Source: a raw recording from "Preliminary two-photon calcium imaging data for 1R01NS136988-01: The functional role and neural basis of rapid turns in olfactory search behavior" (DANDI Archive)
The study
In the fruit fly's central complex, GLNO neurons relay self-motion information through the paired noduli to the compass (EPG) neurons, which track heading. The authors image left and right GLNO neurons in tethered flying flies during mechanical or visual stimulation simulating rotation at different speeds, to ask how mechanosensation contributes to estimating self-rotation during rapid flight turns.

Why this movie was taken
It is one of many recordings in the collection, from a visual yaw motion session in a 3-day-old female Drosophila (sub-21; R76E11-Gal4 driving GCaMP7f and tdTomato). The two noduli lie one above the other; which is the fly's left is not stated. Left panel: GCaMP7f, brighter when calcium rises. Right panel: tdTomato, an activity-independent reference, same field. The file's labels appear swapped, so channels were identified from their dynamics. The excerpt lasts 59.67 s (157 frames, about 0.38 s apart, each averaging 6 raw frames), so faster changes are blurred. Background was subtracted, the image smoothed, and contrast fixed separately for each panel; motion and bleaching were not corrected. Stimulus times, wing movements and scale are not given, and the picture may be rotated or mirrored.

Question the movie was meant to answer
Does GCaMP signal in either nodulus change over the session, do the two noduli change together or differently, and does the tdTomato reference change too?

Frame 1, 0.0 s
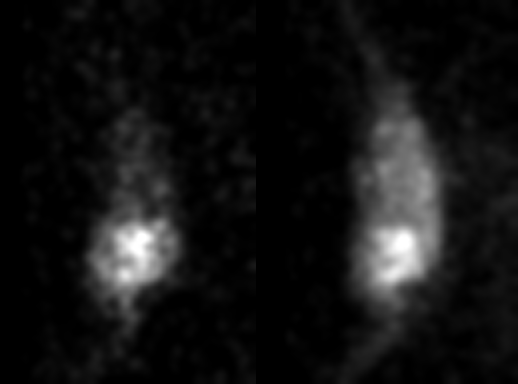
The GLNO neurons in this fly are starting out with unequal calcium on the two sides. GLNO neurons are known from other work to have input arbors in the lateral accessory lobe and gall and to send axons to the noduli, paired neuropils beneath the fan-shaped body. There they contact PEN neurons, whose left-right imbalance shifts the EPG heading bump around the compass. A difference between the two sides can therefore tell the compass which way, and perhaps how fast, the fly is turning. This session probes that signal with visual yaw motion.

GCaMP7f is bright and patchy in the lower nodulus, with a short stretch of neurite visible leaving it, whereas the upper nodulus is only just above background. tdTomato shows that the upper arbor is present, filling an elongated territory with thin processes, probably the axon tracts, leaving at both ends. Its dim GCaMP thus probably means low calcium rather than missing axons.

The reference is also brightest in the lower nodulus, so denser labelling, focal plane or leakage between channels could contribute, but the contrast is stronger in GCaMP. One frame cannot show whether this imbalance is a turn response or a standing difference; that depends on whether it changes while tdTomato stays steady.

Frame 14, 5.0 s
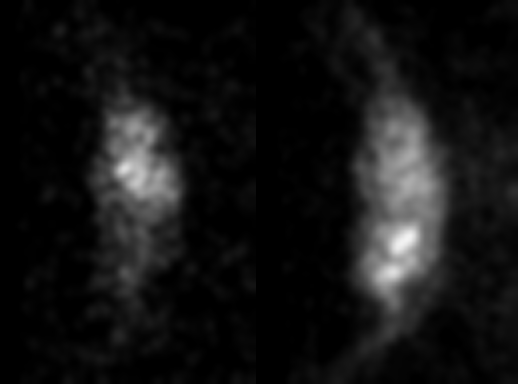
The GLNO neurons have reversed their left-right calcium balance, so the opening imbalance was an active state, not a fixed difference in labelling. The lower nodulus dims by 1.5 s, and by 2.3 s the upper has risen until the two are similar. The lower side dominates again from 2.7 to 4.2 s, then by 5.0 s GCaMP7f is bright in the upper nodulus and weak in the lower. One side rises as the other falls, which neither bleaching nor a shared change in arousal would produce.

tdTomato stays brightest in the lower nodulus and the arbors hold their place, so movement cannot explain the switch. It does change by 10-20%, falling in the lower arbor and rising in the upper along with GCaMP7f, most simply through leakage between channels.

This push-pull pattern is what opposing turn signals would look like, probably as drive to one side's GLNO neurons increases while the other's is withdrawn or inhibited. The switch takes under about 0.8 s, plausible for GCaMP7f following a rapid firing change. Without stimulus or wing data, visual motion and the fly's own turns remain equally possible causes.

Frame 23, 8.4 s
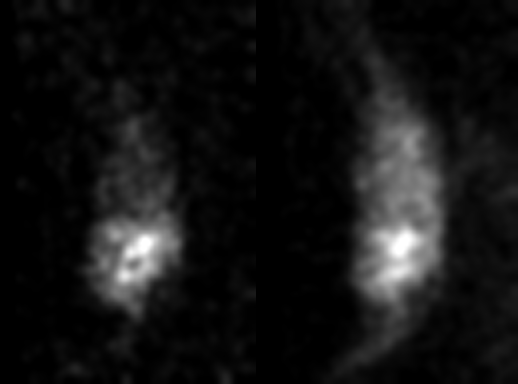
The GLNO neurons of the upper nodulus lose their lead in steps before the lower side fires, so activity on each side looks graded rather than a switch with only two states. The upper nodulus still leads at 5.4 s; by 6.1 s its calcium has fallen by about a quarter and the lower has begun to rise, and only at 6.9 s are the two close to balance. The upper side recovers fully at 7.3 s, then weakens again at 7.6 and 8.0 s. By 8.4 s the lower arbor is at its brightest of this interval and the upper nearly dark.

The upper side was already about halfway down at 8.0 s, while the lower was still quiet. Its final dimness can therefore be explained by lost drive and calcium clearing, without suppression by the other side. The near-balanced stretch could be a slower turn, a pause, or quick alternations blurred by averaging.

tdTomato keeps its shape and position. It changes modestly in step with GCaMP7f, up about 15% in the lower arbor and down a little less in the upper, consistent with leakage, so movement cannot account for the reversal.

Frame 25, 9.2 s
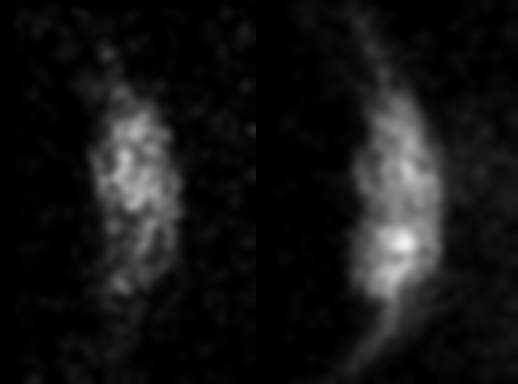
The GLNO neurons swap sides again, and this time the handover takes only about 0.8 s. The lower nodulus loses about half of its strong GCaMP7f signal by 8.8 s, keeping one hot spot, while the upper has already risen to a comparable level. By 9.2 s the upper arbor clearly leads, with faint signal in the neurite at its outer end.

The lower side's fall is about as quick as the indicator allows: in fly visual neurons GCaMP7f took roughly 0.28 s to lose half its signal (PMC10060165). Its firing was probably cut sharply, by inhibition or lost drive, as the other side was recruited. Balance at 8.8 s may be just a crossing point, blurred by averaging and by calcium still clearing, rather than a held state of no rotation.

The upper nodulus peaks lower than its partner did, but it also carries less tdTomato. Relative to that labelling its response is no weaker, so a smaller turn signal need not be assumed. The lower arbor's remaining signal fits calcium still clearing. tdTomato keeps its outline, brightening in the upper arbor and dimming in the lower by around 10-20%, alongside GCaMP7f, consistent with leakage.

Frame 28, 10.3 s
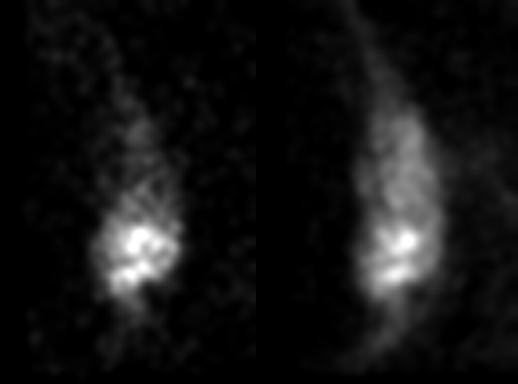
The GLNO neurons hand the signal back to the lower side, ending an upper-side episode that lasted only about a second. At 9.6 s the upper nodulus still leads, with GCaMP7f strongest near its border with the lower one, which is at its dimmest of this interval. By 9.9 s the upper has lost about half of its signal and the lower has gained about a third of its coming rise, so the two are close to equal. By 10.3 s the lower arbor is intensely bright and the upper nearly dark. The fall and the rise overlap, as they would if drive moved from one side to the other in a single rapid exchange. The balanced point is again brief, which favours a crossing over a held state.

Swings in both directions within two seconds suit quick alternating turns, although visual motion and the fly's own steering remain inseparable.

tdTomato holds its position and pattern through the crossing. It brightens by under 10% in the lower arbor and dims by about 15% in the upper, in step with GCaMP7f, as slight leakage would produce. Most of its brightness in the lower arbor is there when GCaMP7f is weak, so it mainly reports labelling.

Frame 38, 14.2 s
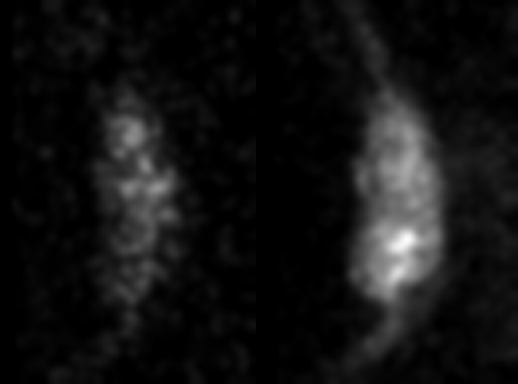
The GLNO neurons of the lower nodulus waver without losing their lead, recover, and only later yield, so a drop on one side need not complete a swap. By 11.1 s the lower arbor has lost about half of its GCaMP7f rise while the upper is still dim. At 11.5 s the upper brightens partway, with the lower still ahead, and by 11.9 s the lower is back at full strength and the upper dim. It stays high from 12.2 to 13.4 s, falls by more than half within one frame step at 13.8 s, and by 14.2 s the upper leads moderately.

The fall at 11.1 s without a matching rise argues against strict mutual inhibition; each side probably also receives its own drive, perhaps withdrawn as a turn slows. The partial approach at 11.5 s returned to the same side, so near-balance is not always a crossing. It could be a brief pause or a small opposite turn blurred by averaging.

tdTomato keeps both arbors in place, with modest changes that mirror GCaMP7f on each side, so movement cannot explain these swings.

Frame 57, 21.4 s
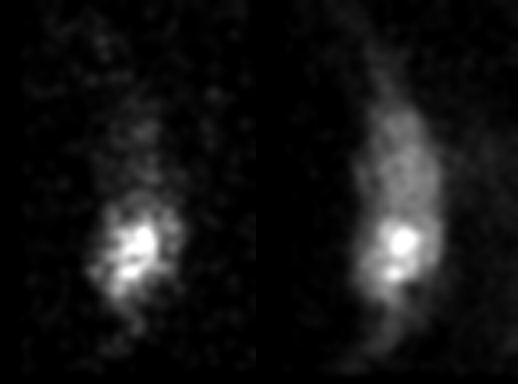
The GLNO neurons of the upper nodulus fire strongly through most of this interval, interrupted by one brief lower-side pulse, and then lose the lead to a lower burst. The upper arbor is bright in GCaMP7f from 14.5 to 15.7 s. At 16.1 s the lower arbor leads clearly and the upper has fallen by more than half, so near-equality at 16.4 s is the handover back rather than a state in which both sides are driven together. The upper leads again by 16.8 s, dips at 18.0 and 18.4 s without a lower rise, and is among its brightest so far from 18.7 to 19.5 s. It then fades until both sides are weak at 20.7 s, and the lower takes over at 21.0 s and is intense by 21.4 s.

The lower pulse is confined to about a second, short enough for a rapid turn, while the upper side's repeated peaks suit successive turns or visual motion in the opposite direction. The dip at 18.0-18.4 s shows that drive to one side can weaken without recruiting the other.

tdTomato keeps both arbors in place. Its lower arbor brightens and its upper dims by roughly 10-15% at 21.4 s, far less than GCaMP7f and consistent with leakage.

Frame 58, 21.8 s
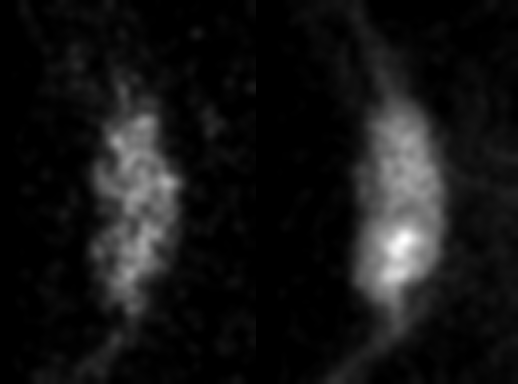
The GLNO neurons of the lower nodulus end their burst within one frame step of about 0.4 s, while the upper side is recruited across its whole arbor. GCaMP7f in the lower nodulus falls from intense to moderate, and the upper rises from nearly dark to a slightly higher level, bringing the two sides close to balance. Because the lower side was still weak at 20.7 s, this burst lasted about a second at most, short enough for a rapid turn.

The lower arbor's remaining signal may be largely calcium still clearing after firing stopped. The upper arbor's rise must be new activity, probably from added drive or release from inhibition. Averaging could also blend a swap into apparent balance, so this may be a crossing rather than a held state.

tdTomato stays in place. Its upper arbor brightens by about 15% and its lower dims by about 7%, the directions expected from slight leakage and far too little to explain the GCaMP7f change.

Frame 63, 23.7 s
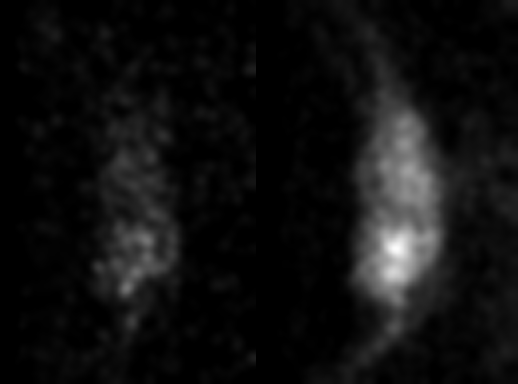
The GLNO neurons complete the swap to the upper side, then quieten on both sides, a shared decline unlike the earlier push-pull. At 22.2 s the upper nodulus clearly leads in GCaMP7f while the lower has dimmed, so the balance at 21.8 s was indeed a crossing. The lower side rises again by 22.6 s to match a weakening upper side. Both then fade, and by 23.3 s both are faint. At 23.7 s the lower has a slight lead, well short of its earlier bursts.

Balance can therefore occur at moderate or low activity, so the sum of the two sides varies as well as their difference. Drive common to both sides was probably withdrawn, perhaps with a pause in visual motion or a change in flight state, and the 0.7 s fade may include calcium clearing after firing dropped.

tdTomato stays bright in both arbors, so focus loss or bleaching cannot easily explain the joint fall.

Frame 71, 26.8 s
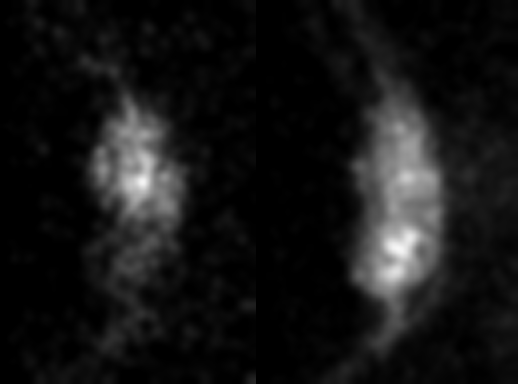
The GLNO neurons leave the shared lull with a strong lower-side burst, then swing the signal to the upper side. GCaMP7f in the lower nodulus goes from faint to intense within one frame step, by 24.1 s, and stays at nearly the same height through 25.6 s while the upper stays dim. The quiet spell was therefore brief, and the cells stayed ready to respond. Because this arbor has lost over half its signal within about 0.4 s before, a level held near 1.5 s probably reflects continued firing rather than slow calcium clearing, as a longer turn or sustained visual motion would produce.

At 26.0 s the two sides cross; by 26.4 s the lower side has collapsed and the upper leads clearly, and by 26.8 s the upper arbor is bright, with signal along its outer neurite. The lower side's fall and the upper side's rise run in parallel, each mostly complete by 26.4 s, so a single redistribution of drive is a simpler reading than withdrawal followed by recruitment.

tdTomato's lower patch stays bright through both the lull and the collapse, so most of it is true labelling. It still varies by around 10-15% in step with GCaMP7f, consistent with leakage.

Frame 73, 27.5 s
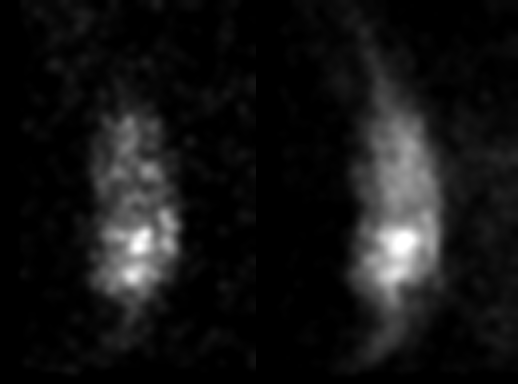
The GLNO neurons hand the signal back to the lower side, ending an upper-side lead of roughly a second. The upper nodulus still leads in GCaMP7f at 27.2 s, with its hot spot near the border and the lower arbor faint. By 27.5 s the lower arbor is bright and the upper has dropped to a modest level, losing the signal in its outer neurite. No gap is seen between one side's loss and the other's gain: both fall within one frame step.

The upper side is not silenced as it was at 21.4 s. It has lost about half of its signal, roughly what GCaMP7f should lose in 0.4 s if firing stopped, so the remainder may be calcium still clearing rather than continued firing.

The lower rise is concentrated in a few hot spots, probably dense clusters of axon terminals. The largest matches the brightest tdTomato patch, so labelling density probably contributes. That patch also brightens, by about a tenth and probably from leakage, but far less than GCaMP7f.

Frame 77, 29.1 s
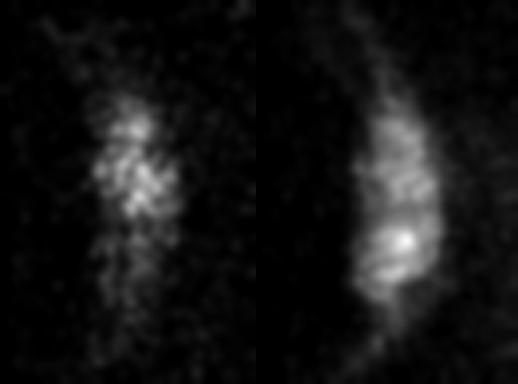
The GLNO neurons of the lower nodulus peak and then wind down in steps before the upper side takes over. GCaMP7f in the lower arbor is strongest at 27.9 s, weaker at 28.3 s and only slightly ahead of a faint upper arbor by 28.7 s. By 29.1 s the upper arbor is bright throughout, with signal in its outer neurite, and the lower is dim. Drive to the lower side was probably withdrawn gradually, as when a turn or visual motion slows, before the upper was strongly recruited within one frame step.

The upper side kept fading until 28.3 s, so its remaining signal at 27.5 s was probably mostly calcium clearing or waning drive, not steady baseline firing. The lower outer neurite stays visible at 28.7 s although its arbor has dimmed, perhaps through slower clearance there or a small focus change.

tdTomato's lower patch dims and its upper arbor brightens slightly, consistent with leakage or focus, but the reference does not reverse.

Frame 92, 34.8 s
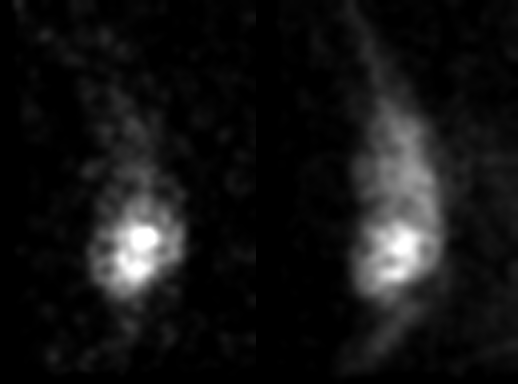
The GLNO neurons of the upper nodulus wax and wane with hardly any answering activity on the lower side, until the lower side fires a strong burst. The upper arbor still leads in GCaMP7f at 29.8 s, fades to rough balance with a weak lower side at 31.0 s, leads again from 31.7 to 32.1 s, and drops until both sides are faint at 32.9 s. It recovers to a good level by 33.7 s, the sides cross at 34.4 s, and by 34.8 s the lower arbor is intensely bright and the upper nearly dark.

The upper side's drive is probably withdrawn and restored in pulses, as with repeated same-direction turns separated by pauses. The lower side shows only a small bump near 31 s and no burst before 34.4 s, so these pauses are not hidden swaps on the timescale of the frames. The upper arbor is nearly as faint at 32.9 s, with its partner quiet, as at 34.8 s, so lost drive alone could explain its dark phases and inhibition is not required.

tdTomato keeps both arbors visible through the lull. At 34.8 s its lower arbor is brighter and its upper dimmer, by far less than GCaMP7f and in the directions leakage would give.

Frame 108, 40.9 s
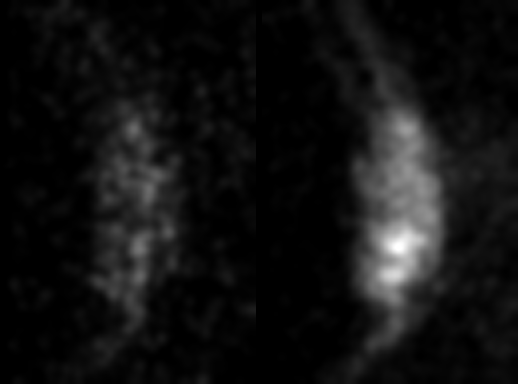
The GLNO neurons of the lower nodulus fire in repeated pulses for nearly six seconds, with no handover, much as the upper side did in the previous interval. GCaMP7f in the lower arbor drops to moderate by 36.0 s, returns to full strength by 36.7 s and is still high at 37.9 s. It then loses most of its signal within one frame step, at 38.2 s, while the upper side rises only slightly. Weaker lower pulses follow, with a low point at 39.0 s, and by 40.2 s the lower arbor is again almost at full strength. It falls away to weak, near-equal signal on both sides at 40.9 s. Successive same-direction turns or visual motion could produce this, and the late peak shows that the drive was not simply running down.

The upper side is nearly dark at 36.7 and 37.9 s and shows low signal at 38.2 and 40.9 s, when the lower is weak. In between, at 39.0 and 39.4 s, it stays dim although the lower is only moderate, so these rises look more like small, brief recruitments than a steady baseline uncovered by lost inhibition.

tdTomato's lower patch stays bright at 39.0 and 40.9 s, so focus loss or bleaching cannot explain the declines.

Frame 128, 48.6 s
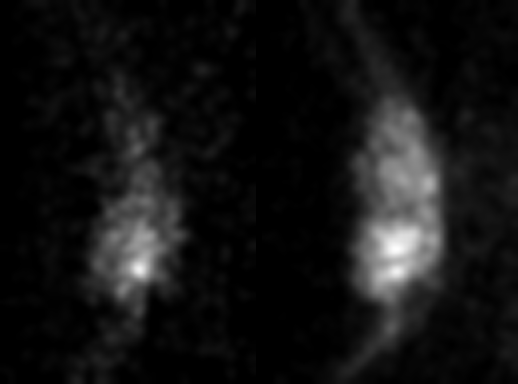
The GLNO neurons leave the lull through the upper side, then pass a strong signal back and forth. GCaMP7f is bright across the upper nodulus by 42.1 s, near its highest of the session so far, with signal in its outer neurites. A brief crossing at 42.8 s, when the lower edges ahead, interrupts this before the upper peaks again at 43.6 s, so the episode is at least two pulses rather than one sustained turn. The upper then fades over about 1.5 s with little lower activity. The lower bursts at 45.9-46.3 s, the upper leads strongly again by 46.7-47.4 s, and the lower returns to near full strength at 48.2 s and is already waning at 48.6 s.

Both sides thus remain fully responsive late in the session, and the last swings are no weaker than earlier ones. The upper arbor is already dim at 45.1 s, before the lower burst and with the lower side weak, so its darkness during the burst needs no suppression by the other side.

tdTomato stays bright in both arbors and keeps its place and pattern. Its slight changes follow GCaMP7f, except that the reference is a little bright on both sides at 48.6 s, far too little to explain the reversal.

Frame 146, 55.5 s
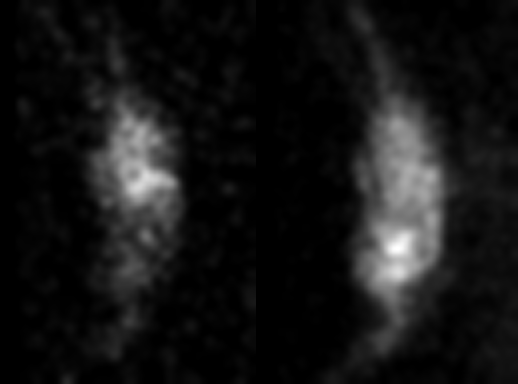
The GLNO neurons flick to the upper side and straight back, then the lower nodulus fires two strong bursts separated by an upper-side pulse. At 49.0 s the upper arbor leads in GCaMP7f, yet by 49.3 s the lower is intense, a reversal within one frame step of about 0.4 s and among the quickest seen. The lower stays high through 50.9 s, fades, and both sides are faint at 51.6-52.0 s. The upper then leads moderately at 52.4 and 52.8 s before the lower returns at 53.2 s and holds to 54.3 s. By 55.1 s the upper leads, and it leads strongly at 55.5 s.

So the two lower bursts were not simply same-direction events with a pause between them: a weaker opposite signal came in the gap, as from a small counter-turn or a reversal of visual motion. The upper arbor's low signal at 53.2 s, almost gone by 54.3 s, fits calcium clearing after that pulse, without suppression by its partner. Its activity at 55.5 s is strongest near the border, as at 9.6 and 27.2 s, probably at a recurring cluster of terminals.

tdTomato persists in both arbors through the lull and does not reverse, so focus loss or bleaching cannot explain these changes.

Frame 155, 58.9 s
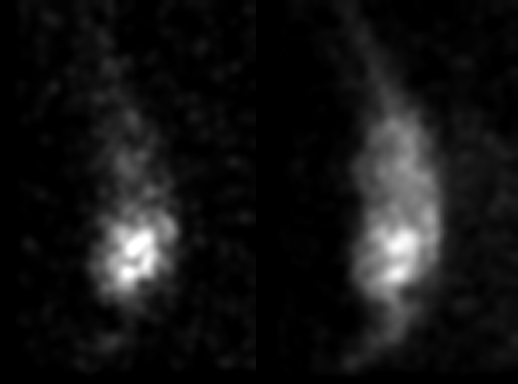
The GLNO neurons of the upper nodulus pulse twice around a weak lower-side rise, then lose the lead to a strong lower burst. The upper arbor still leads in GCaMP7f at 55.8 and 56.2 s, and both sides are weak and nearly equal at 56.6 s. At 57.0 s the lower edges ahead at modest strength, so the similar signals at 57.4 s are most simply the crossing back to the upper side, which leads clearly at 57.8 and 58.1 s. By 58.9 s the lower is intense and the upper faint. Two upper-side turns or visual motions with a small opposite one between them, then a reversal, could produce this.

The lower arbor is dimmer at 58.1 s than at 57.4 s, but it was then still falling from its own small rise. Calcium clearing explains this without a baseline being suppressed when the other side leads.

tdTomato persists through the lull, changing only modestly alongside GCaMP7f, and never reverses. Across the session up to here, then, calcium changes in both noduli, mostly in opposition, with only brief joint lulls, and bursts remain strong near the end.

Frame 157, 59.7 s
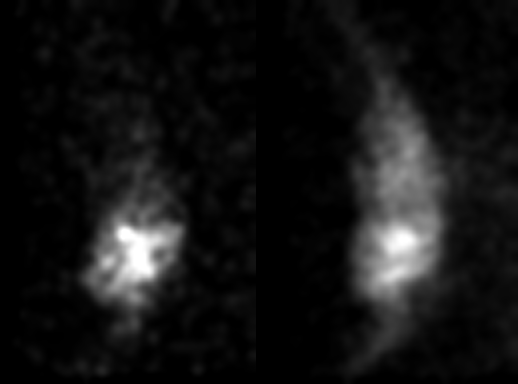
The GLNO neurons of the lower nodulus sustain their burst to the end of the recording while the upper side keeps quietening. GCaMP7f in the lower arbor stays intense at 58.9, 59.3 and 59.7 s, rising by roughly a tenth and spreading over more of the arbor, with signal in its outer neurite at 59.3 s. Because this arbor has dimmed within about 0.4 s before, continued firing is more likely than lingering calcium, as a longer turn or sustained visual motion would produce. The movie stops mid-burst, so its full length is unknown.

The upper arbor fades over these frames to almost nothing, so its faint signal at 58.9 s was probably calcium clearing after its earlier lead. Lost drive explains this as well as inhibition does.

tdTomato keeps its usual pattern and position in both arbors, so the brightening is not a movement effect. The changed hot spots in the lower nodulus could reflect different terminals being recruited, but fine patches in single noisy frames are weak evidence for that. The side-to-side difference remains a calcium signal.

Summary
GLNO neurons carry self-motion signals from the lateral accessory lobe and gall to the paired noduli, where the connectome shows them contacting PEN neurons (PMC9477501). In walking flies, PEN calcium flip-flops between the noduli as the fly turns, and PEN neurons help move the EPG heading signal (PMC5440168). In this flying fly, GLNO calcium alternated in a similar way throughout the minute, with about 26 clear changes of lead and no steady rhythm. The lower side led at 0.0 s, the upper by 5.0 s, the lower at 8.4 s, the upper at 9.2 s and the lower again at 10.3 s. Many handovers took one or two frame steps (0.4-0.8 s), about as fast as the indicator can follow. Others passed through brief shared lulls, as at 23.3-23.7, 32.9, 40.9 and 51.6-52.0 s. Leads could also last: the lower side stayed high from 24.1 to 25.6 s and pulsed without a handover from 34.8 to 40.5 s. Strong bursts recurred to the end. Opposing drive linked to turn direction probably produces this pattern, but visual motion and the fly's own steering cannot be separated without stimulus and wing records.

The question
Yes for GCaMP: both noduli change repeatedly and mostly in opposition (correlation about -0.75, with no lag at this frame rate). The lower dominates at 0.0, 10.3 and 59.7 s and the upper at 26.8 s, while at 32.9 and 40.9 s both are weak. Neither side's average level drifts over the minute. tdTomato changes too, but by only about 20% against more than 130% for GCaMP, and the lower side always stays brighter. Its changes are not random: in each nodulus they follow that nodulus's own GCaMP closely. Movement is under about one original pixel and could account for only a percent or two, and a focus change would not readily raise one arbor while lowering the other, so leakage of GCaMP light is the likeliest cause. The reference is therefore steady enough to rule out movement, but not fully independent, especially as channels were assigned from their dynamics. The movie does not show what drives the changes.

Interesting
First, the movie gives no clear sign that one side suppresses a baseline in the other. The upper arbor is about as dark in lulls when the lower is also quiet (23.7, 51.6 s) as during sustained lower bursts, and its brighter lull at 40.9 s lies just before its own rise. Opposite changes in drive could suffice, though inhibition of already silent cells would be invisible. Confidence is moderate. Silencing one side while recording the other would test it.

Second, both sides sometimes quieten together (23.3-23.7, 32.9, 51.6-52.0 s), so their sum varies as well as their difference. Each lull lasts only one or two frames, which suits short pauses between turns or stimuli better than a lasting change in flight state. I am confident of the lulls, but not their cause. Aligning calcium with wingbeat and stimulus records would test it.

Third, the lower side reaches higher peaks (59.7 s against 26.8 s), but its tdTomato is brighter by a similar proportion. Relative to labelling, the two sides swing almost equally, so the difference is probably expression or focal depth, not stronger drive. Slight clipping of the brightest lower pixels leaves a small true excess possible. Matched yaw speeds in both directions, volumetric imaging and more flies would test it.

